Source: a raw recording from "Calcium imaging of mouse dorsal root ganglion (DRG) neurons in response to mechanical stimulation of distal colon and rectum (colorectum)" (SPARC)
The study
The authors image whole DRGs ex vivo, still connected to the colorectum, to characterise the mechanical and chemical sensitivity of colorectal sensory neurons and map where they lie in thoracolumbar and lumbosacral ganglia.

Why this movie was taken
It is one of many recordings, made across ganglia, mice and stimuli, and not picked for what it shows. It films the S1 DRG of a female mouse, 25.9 weeks, saline group. VGLUT2 sensory neurons express GCaMP6f (brighter when calcium rises); only a small share of a ganglion's neurons serve the colon. The stimulus, read from the file name, is probably graded distension (steps from 15 to 60 mmHg); onset times are not recorded. Widefield; 175 frames over about 35 s (timed from this mouse's other recordings), one kept in 12, so brief events can be missed. Scale not recorded. Top: fluorescence, reduced in size. Bottom: same field, aligned, each spot's rise over baseline relative to its surroundings (black none, white 15%), lightly smoothed; it hides field-wide changes, and focus shifts, movement or debris can light it up. Rings or crescents there during tissue shifts are probably dust.

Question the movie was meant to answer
Do any neurons in this ganglion change calcium during the recording, and if so which, when and how?

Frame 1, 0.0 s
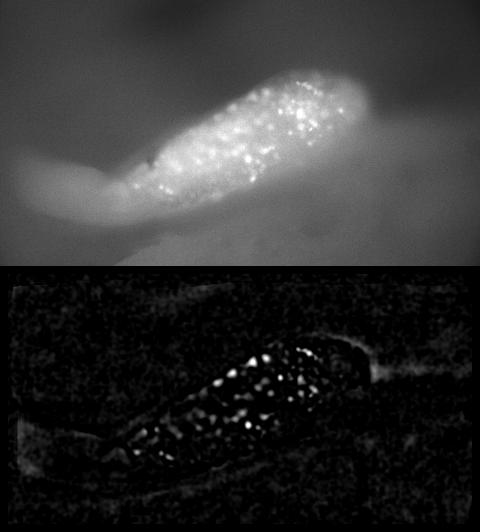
This S1 dorsal root ganglion holds the cell bodies of sensory neurons, each sending one branch to the periphery and one to the spinal cord; the smooth tapering stalk at one end is a nerve or root carrying such axons. Stretch of the colorectal wall opens mechanosensitive channels in afferent endings, and spikes travel along the pelvic nerve. Spikes that invade the soma open voltage-gated calcium channels, so GCaMP6f brightens quickly and fades over roughly a second or more. Distension, if that is the stimulus, should recruit a few scattered somata, with low- and high-threshold afferents joining at different pressures.

Now many VGLUT2 neurons show resting GCaMP6f as rounded somata packed through the ganglion. The small, very bright specks may be calcium-loaded or damaged cells, or autofluorescent pigment. Dozens of spots already stand above baseline, strongest in a row of somata along one margin. So broad an elevation is unlikely to be colonic input alone: the ganglion's outline is lit too, so the tissue probably sits at a slightly different position or focus than during baseline. Activity at the start or early bleaching could add to it. Only independent rises and decays in single cells will identify responders.

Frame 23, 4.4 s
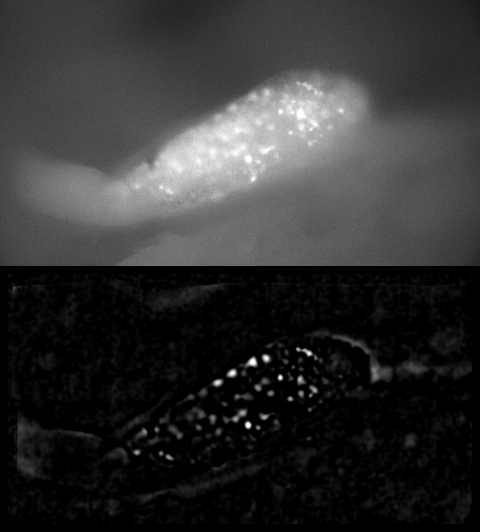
The ganglion's neurons show no clear calcium event over these 4.4 s. The same somata stand above baseline throughout, including the row along one margin, at nearly constant strength, and none visibly joins or drops out between sampled frames.

This steadiness weakens the idea of a burst of activity at the start. GCaMP6f fades within a second or so once firing stops, so a brief volley should have decayed by now. Continuous firing could hold a soma on a plateau, but dozens of cells holding level together, while the ganglion's edge and the non-neuronal tissue around it stay lit too, fits a fixed offset in position or focus better. Rapid early bleaching also looks less likely, since the pattern is not fading.

Either the colorectum has not yet been stretched enough to recruit S1 afferents in view, or their responses are too small, too deep or too brief to catch. Tonic firing hidden under the offset remains possible.

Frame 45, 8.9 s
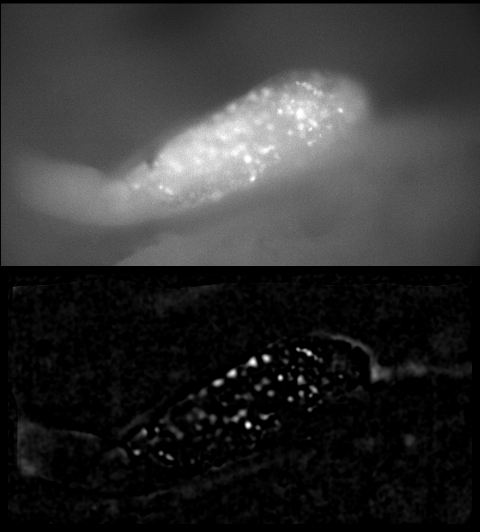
The ganglion's VGLUT2 neurons still show no separable calcium event. The row of somata along one margin and the scattered cells inside keep almost the same elevation up to 8.0 s, and no soma rises or decays on its own.

At 8.9 s the ganglion has probably shifted slightly, since the aligned field now has a blank strip along two edges. The glow around the ganglion's flank and in the surrounding tissue weakens a little, and several somata dim slightly with it. Because non-neuronal tissue changes too, this looks like a small change in position or focus, not a drop in firing, and it adds support for the offset explanation.

The colorectum is still attached through its nerves, so filling or a contraction of its wall could tug the ganglion. That is a guess, as handling or bath flow could do the same, and movement alone does not show that distension has begun or that any S1 afferent has been recruited.

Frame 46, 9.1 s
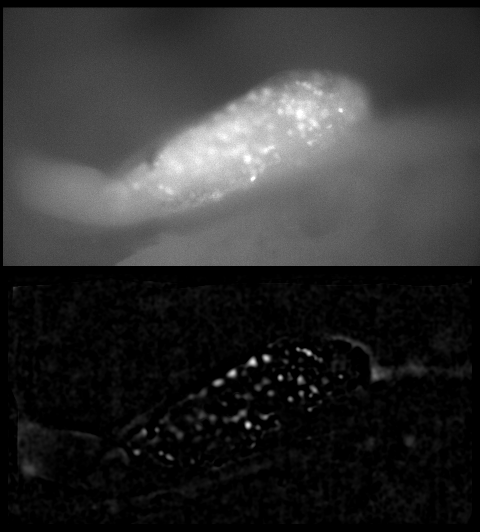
The ganglion is still moving, and no VGLUT2 neuron shows a separate calcium rise. In these 0.2 s the blank strip along the same two edges of the aligned field about doubles, so the shift noted at 8.9 s is continuing in the same direction and already amounts to about one cell diameter. Many small bright specks also look softer and dimmer, as expected if the tissue is slipping slightly out of focus.

After alignment, the row of marginal somata and the scattered cells inside lose a little of their elevation, and so does the ganglion's outline, so the dimming is shared. Firing that began now could lift GCaMP6f in a soma within a few hundred milliseconds, so a brisk response could be starting unseen, but none stands out.

An abrupt, directed displacement after almost 9 s of stillness suits a pull through the attached nerve. In this preparation, published work opens computer-controlled valves onto fluid columns to give sudden pressure steps in the colorectum (PMC6513768), so the first distension step is a likely cause, though a bump to the preparation would look the same. If distension is starting, recruited somata should brighten individually over the next seconds, independently of the movement.

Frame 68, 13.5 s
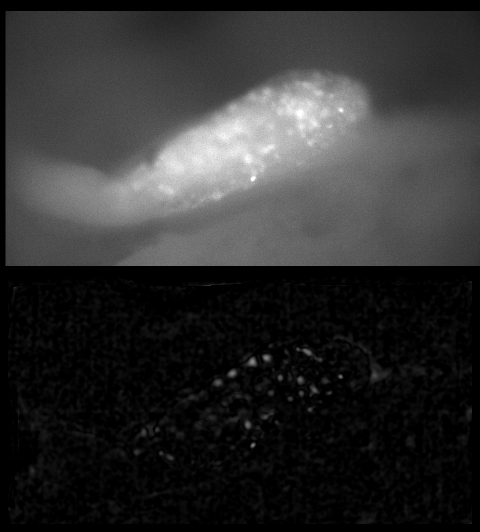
The ganglion has jumped and is now creeping further the same way, while its neurons lose their apparent elevation together, which is not how separate calcium transients would end. About two thirds of the sideways displacement was reached by 9.1 s; the rest builds up slowly to 13.5 s. Over the same seconds the marginal row and the inner somata dim gradually, the nerve stalk and the ganglion's outline fade, and the cell bodies look softer in the raw image. Most likely the tissue is moving to a different depth, so the early "rise" was mainly sharper focus relative to baseline. A shared fall in firing would not dim the surroundings.

One compact, very bright speck on the lower margin strengthens while its neighbours fade, and faint spots begin to appear at the ganglion's rounded pole. Both lie on flanks that slope away from the ganglion's crest, so a change of depth can bring them toward focus as the crest leaves it; a local calcium rise is less likely but not excluded.

A fast jump followed by slow creep is how soft tissue yields to a sudden, maintained load, and a sustained pressure step in the colorectum would supply one. A shifted mount could also creep. No S1 neuron is yet a convincing responder, and defocus could now hide weak responses.

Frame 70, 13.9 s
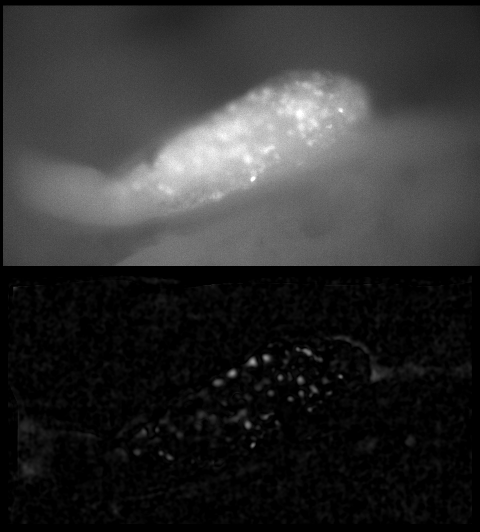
The ganglion has snapped partway back toward its earlier position, and still no VGLUT2 neuron shows a calcium rise of its own. Within 0.4 s the blank strip at the edges of the aligned field shrinks by about half. The nerve stalk, the marginal row of somata and blurred patches inside the ganglion all regain some of the elevation they had lost. Because the neurons recover in step with non-neuronal structures, position or focus explains this better than firing.

The tissue was held away for about 5 s. Published colorectal distension in this preparation uses 5-s pressure steps (PMC6513768), so a first step ending is now the most natural reading. A contraction of the colorectal wall that lets go, or recoil of the mount, could look similar, and no pressure trace confirms the match.

Afferents that fired during a step should lose their calcium over about a second once the wall relaxes. A single cell fading slowly during this pause, after the movement is over, would therefore be a better sign of recruitment than anything that changes with the jump; none stands out yet.

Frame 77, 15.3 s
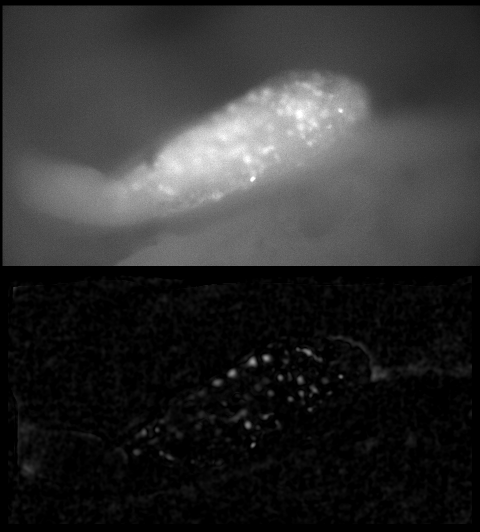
The ganglion rests between its original and its displaced position, and no VGLUT2 neuron shows a calcium transient of its own. Position and sharpness hold steady from 14.1 to 15.3 s. The marginal row and the inner cells recovered a little right after the return and then stay nearly level, at a little over half of their opening strength, and the glow over the nerve stalk follows the same course. Neurons and nerve border recovering together points to partly restored focus.

The slight fading of the stalk and the blurred patches at 15.3 s comes without any change in the tissue's position or sharpness, so it is not evidence of a change in firing.

If the hold was a pressure step, this is the unloaded interval after it. Calcium left by afferents that fired during the step should be decaying now, cell by cell, in tissue that has stopped moving. No soma does this visibly, which argues against strong recruitment by the first step among the cells in focus, though small or deep signals could be missed. The incomplete return suggests that the tissue relaxes slowly or has resettled slightly.

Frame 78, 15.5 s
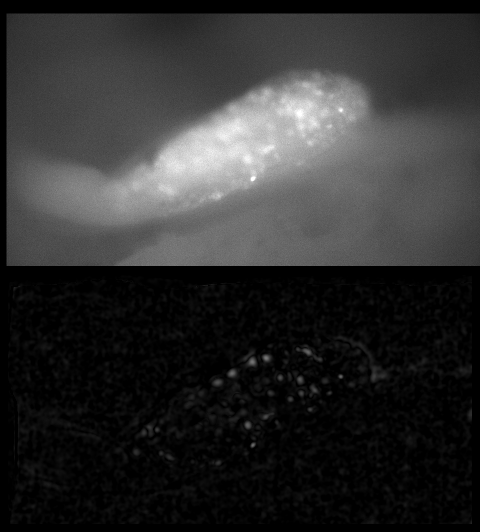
The ganglion is displaced again, and no VGLUT2 neuron shows a calcium rise of its own. In 0.2 s the blank strip along the same two edges more than doubles, so this jump already exceeds the full displacement reached during the first hold. Cell bodies and specks in the raw image also soften, as expected if the tissue moves during the exposure or changes depth.

The marginal row and several inner somata dim by about a quarter, while the glow over the nerve stalk and the ganglion's outline weakens too. That shared loss fits movement better than falling activity, and 0.2 s is short for GCaMP6f to decay much.

A second, stronger shift in the same direction, 6.6 s after the first, fits a 5-s pressure step, a short pause and then a higher step, as in a graded distension series. Colorectal contraction or a repeating bath disturbance could also recur, and two shifts do not establish a rhythm. If this is a higher pressure, high-threshold afferents may join, and they should brighten individually over the next second or so.

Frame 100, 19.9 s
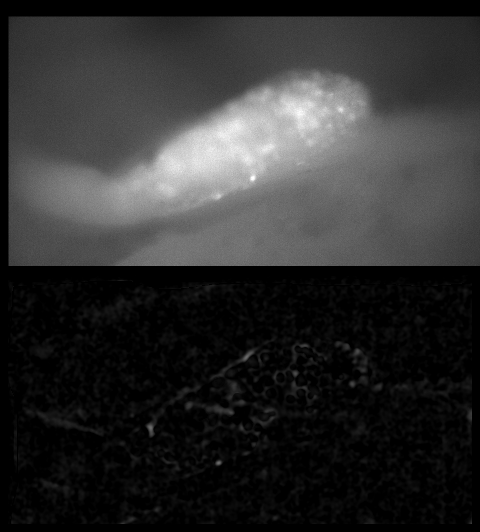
The ganglion has moved into a new position and focal depth and stays there, with no VGLUT2 neuron showing a convincing calcium transient. Between 15.5 and 16.3 s the marginal row and most inner somata lose much of their elevation together. Rims appear around soma-sized dark centres, with a continuous line along the margin, while cell bodies soften in the raw image. Defocus probably explains this, as it spreads light from each soma into its surroundings.

A cluster of spots at the ganglion's rounded pole, faint in the first hold, strengthens by about 17 s. A second speck further along the lower margin and a bright wedge where the ganglion meets the stalk strengthen with it. In the raw image the pole, which was a featureless haze at first, now shows cells and a crisper edge. These parts slope away from the crest of the ganglion, so a depth change that blurs the crest would bring them into focus. The wedge lies at the ganglion's border and follows the same course, so tonic firing of the pole cells is an unlikely explanation, though not excluded.

A displacement held for more than 4 s, stronger than the first, fits a second and higher pressure step in the colorectum pulling through the nerve. A slipped mount remains possible.

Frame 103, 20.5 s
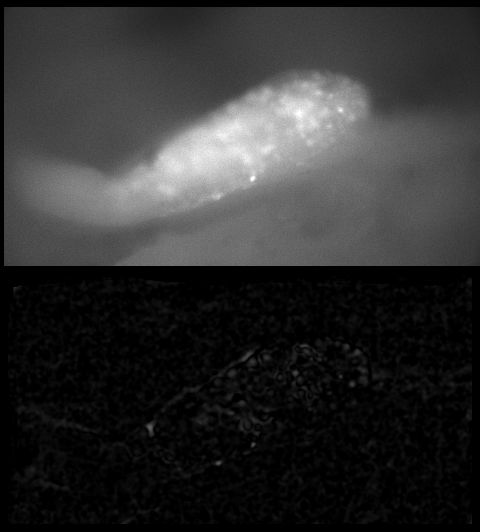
The ganglion is moving back from the position it had held for about 5 s, and no VGLUT2 neuron shows a convincing calcium rise of its own. Little changes until 20.1 s. By 20.3 s the rims around soma-sized dark centres start to break up. By 20.5 s the blank strip beside the aligned field has roughly halved, and faint soma-sized spots return along the margin where the row stood before. Returning focus explains this best, because the somata reappear together as light once spread around them is regathered, and non-neuronal structures change at the same time.

The spots at the rounded pole weaken but persist, as does the second speck on the lower margin. Their fading with the return supports a focus effect, though low tonic calcium is still possible.

This reversal makes a slipped mount less likely. Two holds of about 5 s, each ending in a quick partial return, match published 5-s distension steps (PMC6513768) better than irregular contractions or bath flow.

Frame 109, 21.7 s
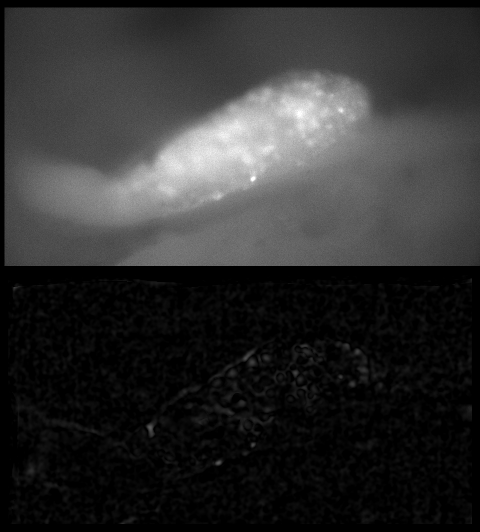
The ganglion has stopped partway through its return, and no VGLUT2 neuron shows a separable calcium rise. Over these 1.2 s its position does not change, the somata inside keep nearly the same mix of weak spots and dark-centred rims, and the marginal row stays far below its early strength. The return I described at 20.5 s is therefore incomplete: the tissue rests at an intermediate depth and position, as if a pull had been released but the tissue had not fully recovered.

The clearest change is outside the cell bodies. A diffuse patch near the far end of the nerve stalk reappears by 20.7 s and persists to 21.5 s. The same patch was lit in the opening seconds and during the previous pause, so its return follows the tissue's position. Axons can carry calcium signals, but a blurred patch that tracks position is more likely a focus effect.

The spots at the rounded pole and the speck on the lower margin hold nearly steady. If this is the pause after a second pressure step, afferents that fired should now be losing calcium one by one; no soma shows such a decay, so strong recruitment among the cells in focus is unlikely.

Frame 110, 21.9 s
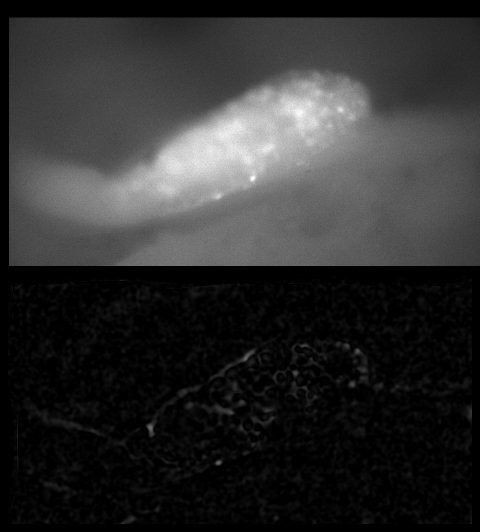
The ganglion is pulled away again, and no VGLUT2 neuron shows a calcium rise of its own. In 0.2 s the blank strip along the same two edges more than doubles, so the rest I described at 21.7 s was only a pause of about 1.5 s. The rims around soma-sized dark centres strengthen together with the line along the ganglion's margin and the edge of the nerve stalk, while somata soften in the raw image. Light spreading from defocused cells explains this better than firing. The diffuse patch near the stalk's far end fades as the tissue leaves its resting position.

This third outward shift follows the earlier ones at roughly 6.5 s spacing, each held for 5 s before a brief return. Published graded distension in this preparation uses valve-driven steps of 15, 30, 45 and 60 mmHg, each lasting 5 s (PMC6513768), so a third step is the likeliest driver, though no pressure record confirms it. Rhythmic colorectal contraction or pulsed bath flow would have to copy that timing.

Spots at the rounded pole strengthen with the shift, as do the lower-margin speck and the wedge at the stalk junction, so they are following depth and do not count as responders.

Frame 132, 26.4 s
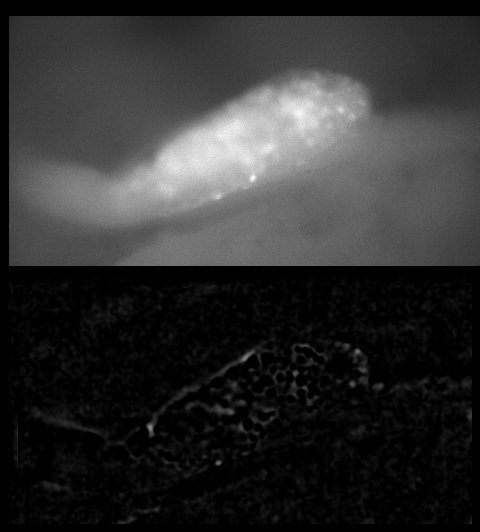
The ganglion stays pulled into its displaced position for about 4.5 s, and no VGLUT2 neuron shows a calcium rise of its own. Dark, soma-sized centres with bright rims become more distinct by 22.7 s and deepen slightly afterwards, and the marginal row has now lost all of its elevation. The line along the ganglion's margin and the edge of the nerve stalk broadens and then holds, which fits a quick move to a different plane followed by slight further settling. The dark centres are probably in-focus light lost from somata, not cells whose calcium has fallen, because the non-neuronal border changes with them.

The spots at the rounded pole and the speck on the lower margin hold or creep up slightly, as does the wedge at the stalk junction. None shows the rise and decay expected of a volley of spikes.

The hold is as long as the first two, as a third 5-s distension step would be. Its displacement is about the same as the second one's, so if the pressure is higher, the tissue has little slack left to give. Weak responses from recruited afferents could still be lost in the blur.

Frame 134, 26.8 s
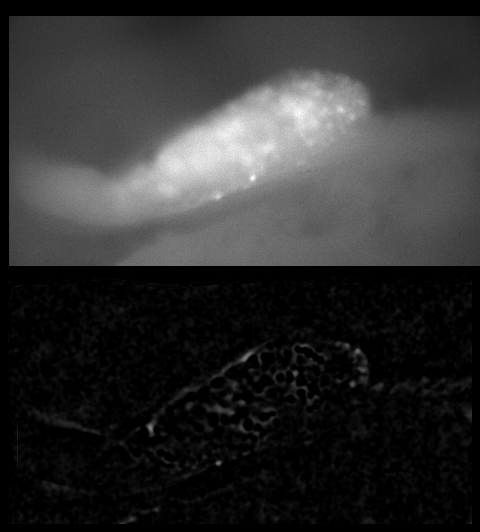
The ganglion is still held in its displaced position, and no VGLUT2 neuron shows a calcium rise of its own. From 26.4 to 26.8 s its position and the sharpness of its cells stay the same. The faint thinning of the line along the margin and of the hazy patches beyond the ganglion at 26.8 s is very small and comes with no movement of the tissue itself, so it says nothing about firing.

The dark-centred rims inside the ganglion persist, as do the spots at the rounded pole and the speck on the lower margin, all at nearly constant strength. There is no sign of newly recruited afferents late in this hold, when a slowly adapting afferent would still be firing if the colorectum were under pressure.

The first two holds ended after 5 s. This one has now lasted about as long, so a release would be due almost at once if a regular series of distension steps is driving the ganglion.

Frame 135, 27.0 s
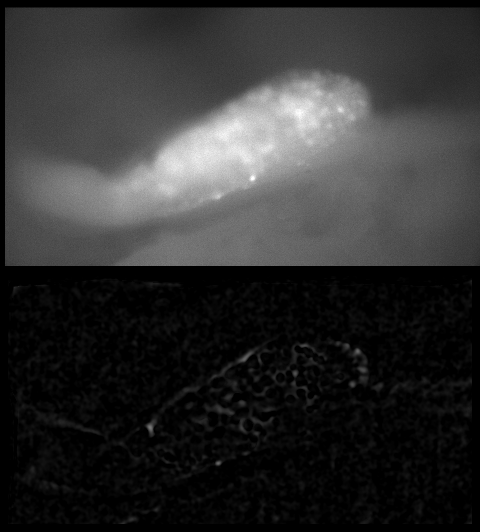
The ganglion is now clearly moving back, ending a third hold of 5 s, and no VGLUT2 neuron shows a calcium rise of its own. In 0.2 s the blank edge strips halve, and the bright speck on the lower margin looks a little crisper. The rims around soma-sized dark centres thin, but most persist along with the margin line, so depth has probably recovered less than sideways position. Loss of rims with returning position fits refocusing, not a change in firing.

This return follows those at 13.9 and 20.5 s by about 6.5 s each time. Holds of 5 s with pauses of about 1.5 s are what a valve-driven series of distension steps would give; published work in this preparation uses 5-s steps (PMC6513768). A colorectal contraction that copied this timing three times is much less likely.

The spots at the rounded pole stay nearly level through the movement. No afferent has visibly been recruited, though weak responses could still hide in the blur.

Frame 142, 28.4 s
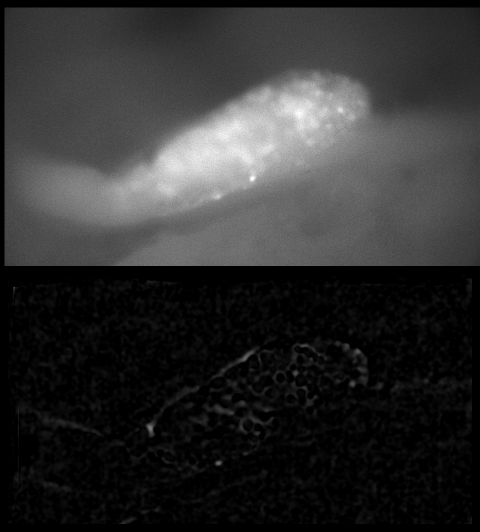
The ganglion pauses partway back, as it did at about 21 s, and no VGLUT2 neuron shows a calcium rise of its own. From 27.0 to 28.4 s its position and sharpness do not change. The marginal line and the dark-centred rims persist. The spots at the rounded pole weaken slightly, unevenly and without a common decay, while the speck on the lower margin and the wedge at the stalk junction dip by about a tenth with them. The tissue therefore seems to rest at an intermediate depth, with refocusing still incomplete.

If the colorectum is now unloaded between distension steps, new firing is not expected here. What should appear is the tail of any earlier response: GCaMP6f in a recruited soma would keep falling for a second or so after the tissue has stopped moving. No cell shows that tail clearly, which argues against strong recruitment of in-focus S1 afferents by the third step, though weak, deep or blurred responses could be missed.

The earlier pauses lasted about 1.5 s, so the next outward shift is due, but the tissue has not moved yet.

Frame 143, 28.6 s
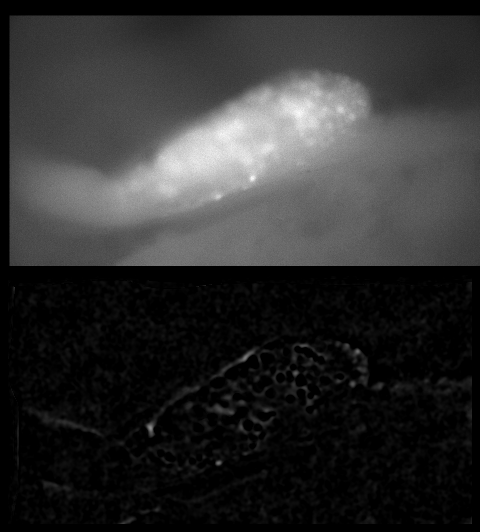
The ganglion is pulled outward again, and no VGLUT2 neuron shows a calcium rise of its own. In 0.2 s the blank strip along the same two edges about doubles. Cell bodies and fine specks soften, and dark soma-sized centres widen through the ganglion and along its lower margin. The stalk's edges gain a little glow at the same moment, so light lost from defocused somata explains this better than a shared fall in calcium.

Four outward shifts now lie about 6.4 to 6.7 s apart, separated by holds of 5 s. Published graded distension in this preparation has four steps of 5 s, at 15, 30, 45 and 60 mmHg (PMC6513768), so the fourth and highest pressure has probably just been applied. Without a pressure record this stays an inference, but spontaneous contractions need not keep such even holds and pauses.

Some spots at the rounded pole strengthen slightly with the pull, and so does the wedge at the stalk junction. They again follow depth, so no afferent recruitment is visible with this step.

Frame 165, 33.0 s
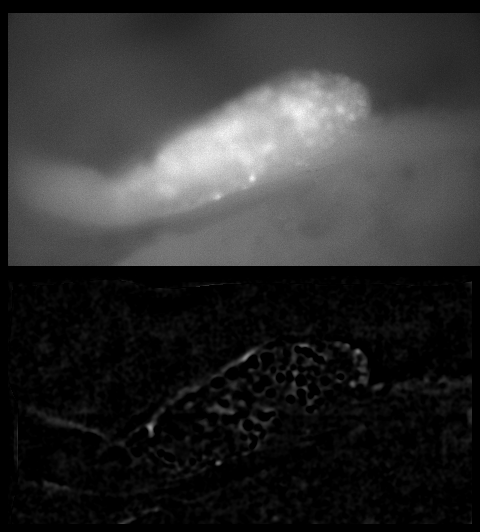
The ganglion stays displaced for a fourth hold of about 4.4 s, and no VGLUT2 neuron shows a calcium rise of its own. By 29.4 s the line along its margin has thickened and the blank edge strips have narrowed slightly, then both nearly level off. The outward pull therefore peaked near 28.6 s and eased a little as the tissue settled at its new depth. A dark area where the ganglion narrows into the stalk grows slowly, while dark centres along the lower margin become less distinct, so the tissue may also be tilting slightly.

The spots at the rounded pole and the lower-margin speck stay nearly level, and the wedge at the stalk junction gains only a little, without the peak and decay of a spike volley.

If this is the highest pressure of a graded series, both low- and high-threshold afferents should be firing now. That none stands out suggests few or no strongly responding colorectal cells in the focused parts of this ganglion. Few are expected: in earlier work from this preparation only about 8% of recorded colorectal afferents lay in S1, most being in L6 (PMC6513768). Weak responses blurred by defocus, or steady firing that mimics the hold, are not excluded.

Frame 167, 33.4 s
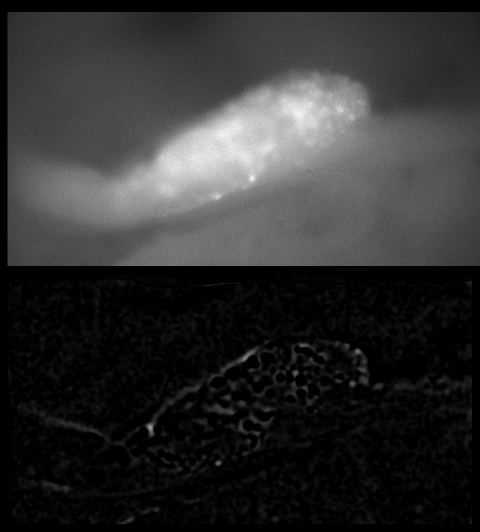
The ganglion is probably starting its fourth return, and no VGLUT2 neuron shows a calcium rise of its own. The tissue holds still through 33.2 s. By 33.4 s the blank edge strips narrow slightly, as they would if the preparation began to move during the exposure. The dark-centred rims and the margin line mostly persist, so depth has hardly recovered.

A return now, about 5 s after the fourth outward shift, is what the end of a fourth 5-s distension step would give. The timing repeats that of the three earlier holds, so a controlled pressure series remains a better explanation than spontaneous colorectal contraction.

The spots at the rounded pole and the lower-margin speck stay nearly level through the movement. No soma brightens independently, so there is still no sign of recruited colorectal afferents, though blur could hide weak responses.

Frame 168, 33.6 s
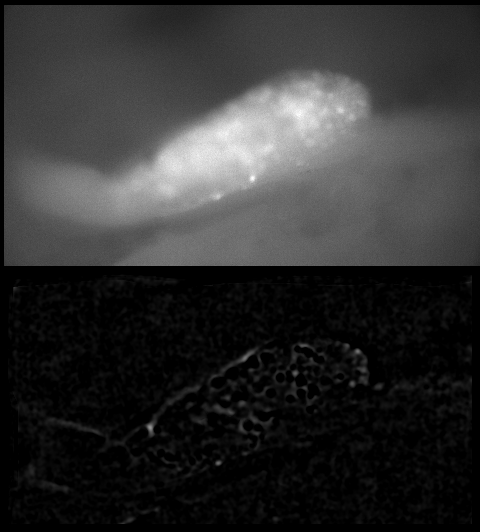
The ganglion is now clearly moving back, confirming the fourth return I thought was starting at 33.4 s, and no VGLUT2 neuron shows a calcium rise of its own. In 0.2 s the blank edge strips shrink by about half, and the specks and small somata toward the rounded pole look slightly crisper, as if motion blur or defocus has eased. The glow along the stalk's edges weakens a little, but the dark-centred rims and the margin line barely change, so sideways position is again recovering before depth, as it did at 27.0 s.

Clear returns now fall at 13.9, 20.5, 27.0 and 33.6 s, within about 0.1 s of an even 6.6 s spacing. Four holds of 5 s, each released in a fraction of a second, correspond to the four 5-s pressure steps published for this preparation (PMC6513768), so the ganglion's movement probably reports distension and release of the colorectum. The pressures themselves are not recorded.

The rounded-pole spots and the lower-margin speck remain level, so this release brings no visible loss of calcium from a previously active cell. Weak or steady firing could still be hidden.

